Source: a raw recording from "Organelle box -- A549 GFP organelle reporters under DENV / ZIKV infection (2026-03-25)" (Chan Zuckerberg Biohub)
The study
Live A549 human lung adenocarcinoma cells, each well carrying one GFP-tagged organelle marker, were imaged in 3D every 6 hours on a spinning-disk confocal, in two uninfected wells, one with Dengue virus and one with Zika virus.

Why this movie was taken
It is one uninfected control field, from well B3, in a collection that lets one marker be compared across conditions. Left panel: GFP-tagged ACTB, a marker for the actin cytoskeleton, as a maximum projection that may not span the cells' whole depth, reduced in size and shown at gamma 0.7 with fixed contrast; the brightest parts can saturate. Right panel: label-free phase of the same field, one plane, reconstructed from brightfield. Scale 0.353 µm per pixel. There are only 4 frames, at 0, 6, 12 and 18 h after the first; cells can move, divide or detach unseen between them. Filming began a few hours after virus was added to the infected wells. No nuclear or infection channel is shown, and bleaching, drift and focus are uncorrected. Fields of one well may overlap and are not independent replicates. Nobody chose this field for what it shows.

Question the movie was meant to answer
Without virus, what do the actin reporter, cell shape and cell number do over 18 h, as a baseline for the infected wells?

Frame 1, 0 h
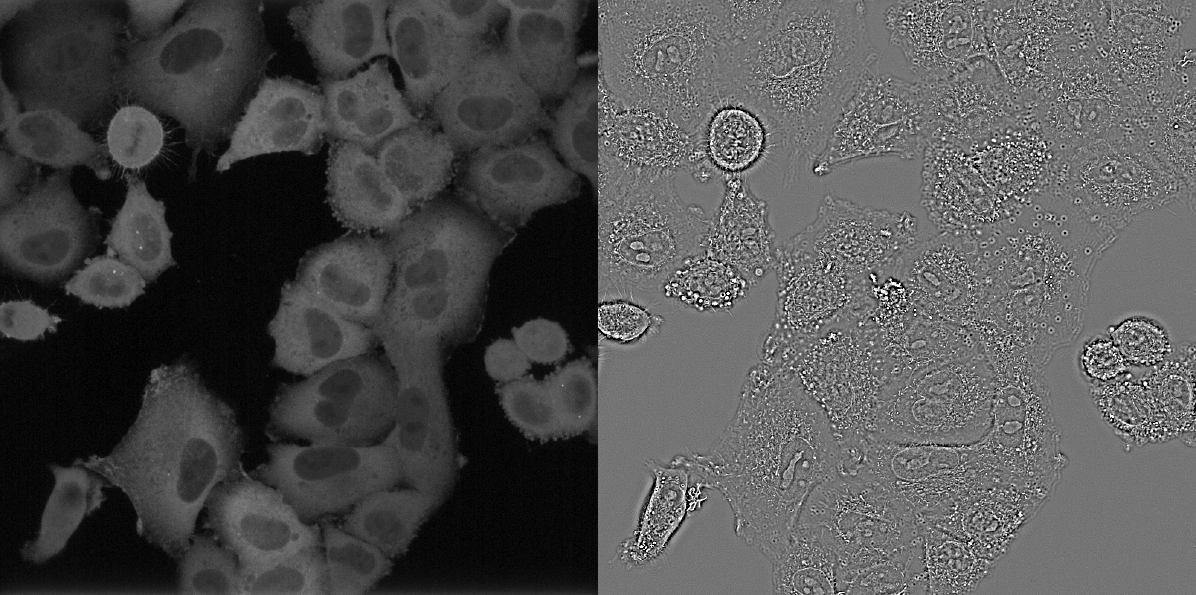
A549 cells are epithelial, lung-derived cells that crawl, adhere to one another and divide by continually remodelling actin. Monomers assemble into filaments that push out lamellipodia and filopodia, tension the cortex and anchor the cell to its substrate, then disassemble and are reused. GFP-ACTB reports both pools, so an even glow is probably largely monomer and fine, unresolved filaments, while locally bright structures suggest concentrated filaments. This uninfected field sets the baseline of movement, growth and division against which virus effects can be judged.

The culture is subconfluent: cohesive cells cover nearly four fifths of the field in phase, leaving bare substrate at both flanks. The dark gap between the GFP-bearing islands is not all free space, because at least three flat cells with no detectable GFP-ACTB fill its middle. Actin fills the cytoplasm and is lower in the nuclei, several of which are already lobed or paired, and there are few obvious stress fibres. It is enriched in small edge spikes and in the ruffled, fibrous corners of the large spread cell, which suggests active protrusion or adhesion there. Compact cells look brighter than flat ones, perhaps because they are thicker rather than richer in actin. One cell has rounded up, trailing fine radial fibres, and excludes GFP-ACTB from a central bar about 14 by 4 µm. That is most likely the metaphase plate seen edge-on, in a cell held by retraction fibres. Other rounded cells, including the small cluster across the gap, could be recently divided or poorly attached; one frame cannot tell.

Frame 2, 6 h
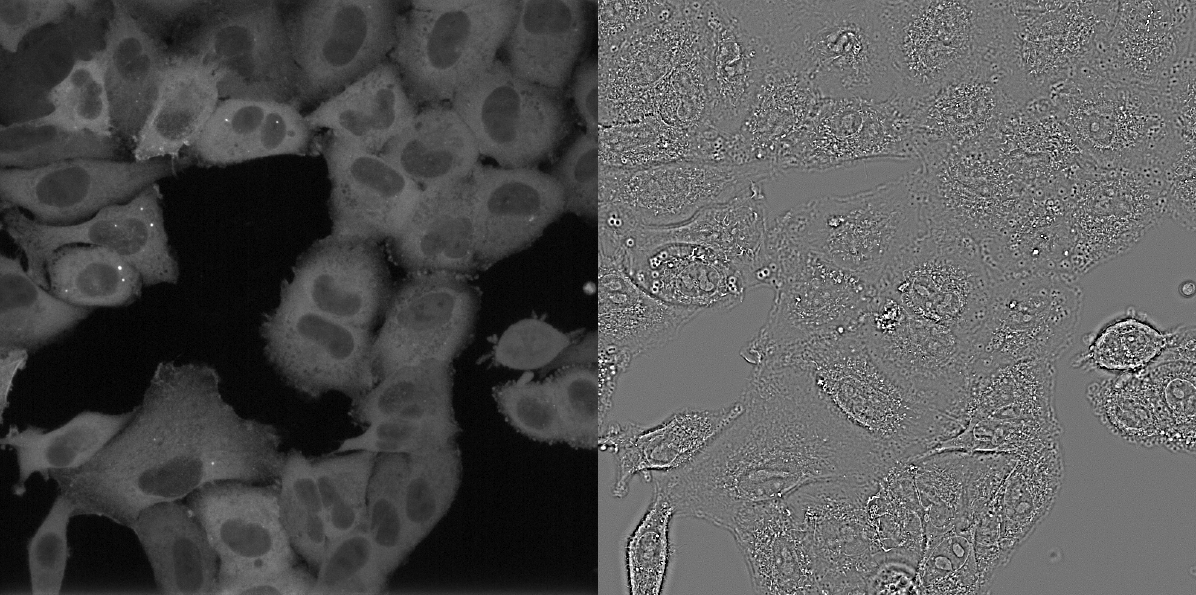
The epithelial cells keep crawling, spreading and probably dividing, as a healthy control should, and together they cover more substrate: the bare patch on the left flank shrinks as cells advance into it. The metaphase-like cell is no longer round, and two bright, spread cells now lie nearby, one with a spiky, actin-rich margin. They are plausibly its daughters re-adhering after division, though the 6 h gap hides cytokinesis and migrating neighbours could also explain them. Two compact cells just below have flattened, and the actin puncta they already carried are larger and brighter; these could be actin-coated vesicles or reporter aggregates. The large spread cell still holds a fibrous, ruffled edge, which fits sustained protrusion. Across the gap, one small rounded cell has become lemon-shaped with short, blunt protrusions. It still looks thick and refractile, so it may be trying to attach but has not spread; its partner cannot be traced.

The cells without detectable GFP-ACTB still occupy the middle of the dark gap and have visible nuclei and granular cytoplasm in phase, so GFP alone undercounts cells and overstates free space.

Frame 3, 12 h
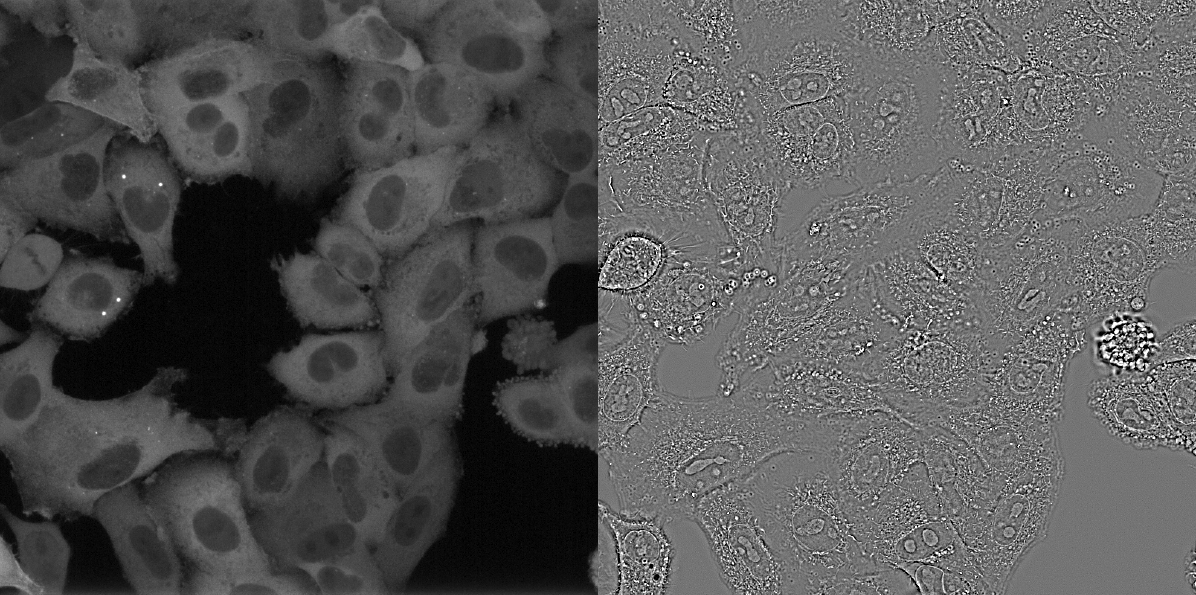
The uninfected culture is turning over: one cell is dividing while another appears to be dying. At the left margin, beside the puncta-bearing cells, a rounded cell excludes GFP-ACTB from a narrow central bar, about 15 by 3 µm, most likely the metaphase plate, and fine fibres still tether it to the substrate. It repeats the pattern of the rounded cell at 0 h. The lemon-shaped cell across the gap has apparently become a cluster of beads, strongly refractile in phase but dimmer in GFP-ACTB. That fits apoptotic blebbing, in which actomyosin contraction bulges the membrane (PMC8087448), though extreme mitotic blebbing is not excluded. If it was attaching at 6 h, it did not succeed.

The large spread cell has withdrawn its broad upper front. That edge is now a smooth concave arc lining a small remaining hole of bare substrate, probably under contractile tension between adhesions, with ruffled patches left at one end and a ruffled lower-left corner. The hole is what is left of the left-hand gap after cells advanced from several sides, including cells without detectable GFP. The puncta-bearing neighbours have separated, and each probably still carries bright spots, although single spots cannot be matched across 6 h.

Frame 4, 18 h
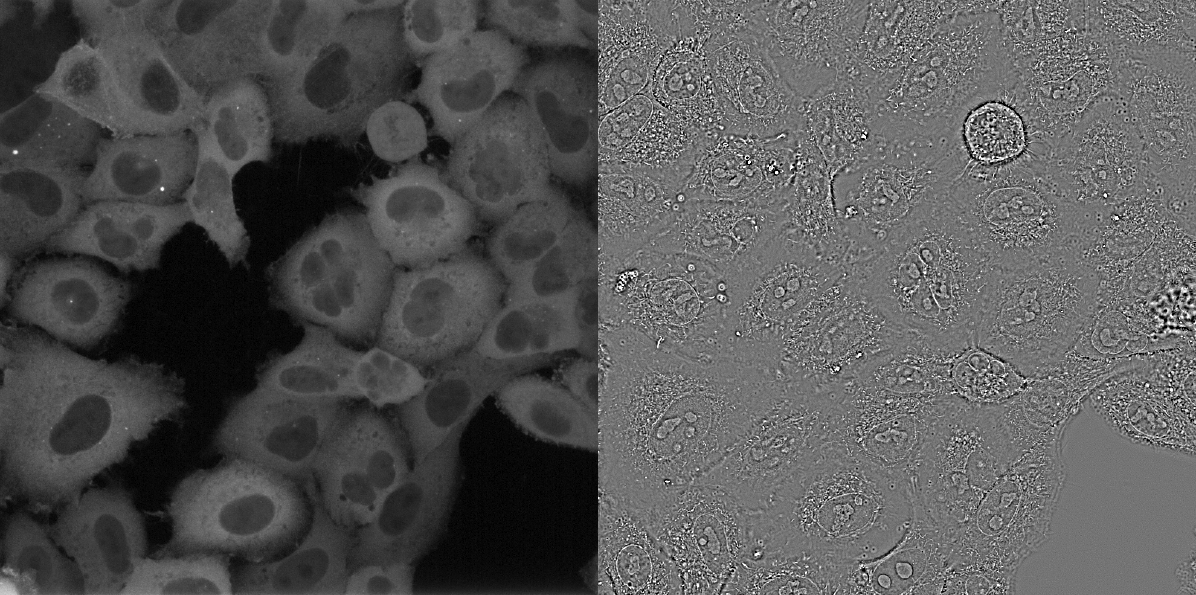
The uninfected epithelium keeps dividing and spreading, and it has sealed the left-hand gap, leaving bare substrate mainly at the lower right. The metaphase cell is gone, leaving only flattened cells nearby, so it probably finished mitosis, although I cannot identify its daughters. Another cell has rounded up at the upper right, with a refractile border and fine tethering fibres. It excludes GFP-ACTB from an irregular central band about 12 by 4 µm, so it is probably in mitosis, with chromosomes near the plate but less neatly aligned or seen obliquely. The beaded cell probably persists as a compact granular remnant at the right edge, lying over other cells with no matching beads in GFP-ACTB, which favours death over mitotic blebbing.

Cells have also closed the upper part of the right-hand gap. The central dark area still holds about four cells with no detectable GFP. The large spread cell again has a broad, ruffled front and now spans the place where the small bare hole was, so its smooth arc was a passing phase, probably contractile. Several cells have lobed or multiple nuclei, as they did from the first frame, perhaps from faulty divisions; without virus, this belongs to the baseline. Fewer very bright puncta remain around the puncta-bearing cells, so these deposits can probably be lost or dispersed within hours.

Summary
These uninfected A549 cells spread, adhere and divide by repeatedly assembling and dismantling actin. GFP-ACTB reports monomers and filaments together, so the reporter fills the cytoplasm, looks lower in nuclei, and stands out mainly in marginal spikes, ruffles and puncta. At 0 h, cohesive cells bordered bare substrate at both flanks, and a rounded, tethered cell excluded actin from a central bar, most likely a metaphase plate; by 6 h it was no longer round. At 12 h a second rounded cell showed the same bar and was gone by 18 h, when a third had rounded up with a less regular central band. Cytokinesis was never seen. The left-hand gap shrank at each frame and had closed by 18 h. The large spread cell beside it went from a ruffled front (0 and 6 h) to a smooth concave edge around the last hole (12 h) and back to a broad front across it (18 h), as expected if protrusion and contraction alternate. Across the right-hand gap, one cell became lemon-shaped by 6 h and beaded by 12 h, and probably died.

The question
The movie answers partly. The reporter's general distribution held through all four frames, with no obvious collapse or widespread stress-fibre formation, although local spikes, ruffles and puncta changed. Mean brightness over GFP-bearing cells rose about 10% by 6 h and then stayed level, so there was no net loss of signal; bleaching and cell thickness still confound it. Cells repeatedly changed between rounded, spread and elongated shapes (0, 12 and 18 h for rounding). Bare substrate in phase fell steadily, from roughly a quarter to a fifth of the field to about a tenth or less. Cell number changed much less: a count by eye gave about 35 GFP-bearing cells at 0 h and 41 at 18 h, with 3 and then 4 cells lacking GFP. Cells cut by the field edge make that difference uncertain, and division cannot be separated from migration, but spreading probably contributed much of the added cover. The baseline includes probable mitoses and one probable death, so neither rounding nor isolated blebbing alone indicates infection. One field cannot give rates.

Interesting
First, cells with no GFP above background occupy the gaps between bright cells, clearly in phase at all four times. Their presence is fairly certain; the cause is not, and reporter silencing or a mixed population are possibilities. Another field of the same well also holds cells bright enough to saturate, so expression is uneven. Phalloidin staining with GFP genotyping would tell whether they lack the tag or actin itself.

Second, several cells have lobed or multiple nuclei from 0 h onward, including one central cell at 18 h with about four nuclear lobes. Failed cytokinesis, mitotic slippage or simply irregular nuclei could explain this. In other cells, mitotic slippage led to widely deformed nuclei (PMC13672370), and GFP-actin itself has been reported to disturb spreading and migration (PMC3151273). I am confident of the shapes, not the origin. A DNA and lamin stain, with imaging every few minutes and untagged cells alongside, would separate these.

Third, a few cells carry bright GFP-ACTB puncta, most conspicuous at 6 and 12 h and fewer near their original neighbourhood at 18 h. They could be actin-coated vesicles, reporter aggregates or lysosomal GFP; my confidence in any one is low. Phalloidin, endosome and lysosome markers, and photobleaching recovery would distinguish dynamic filaments from inert deposits.

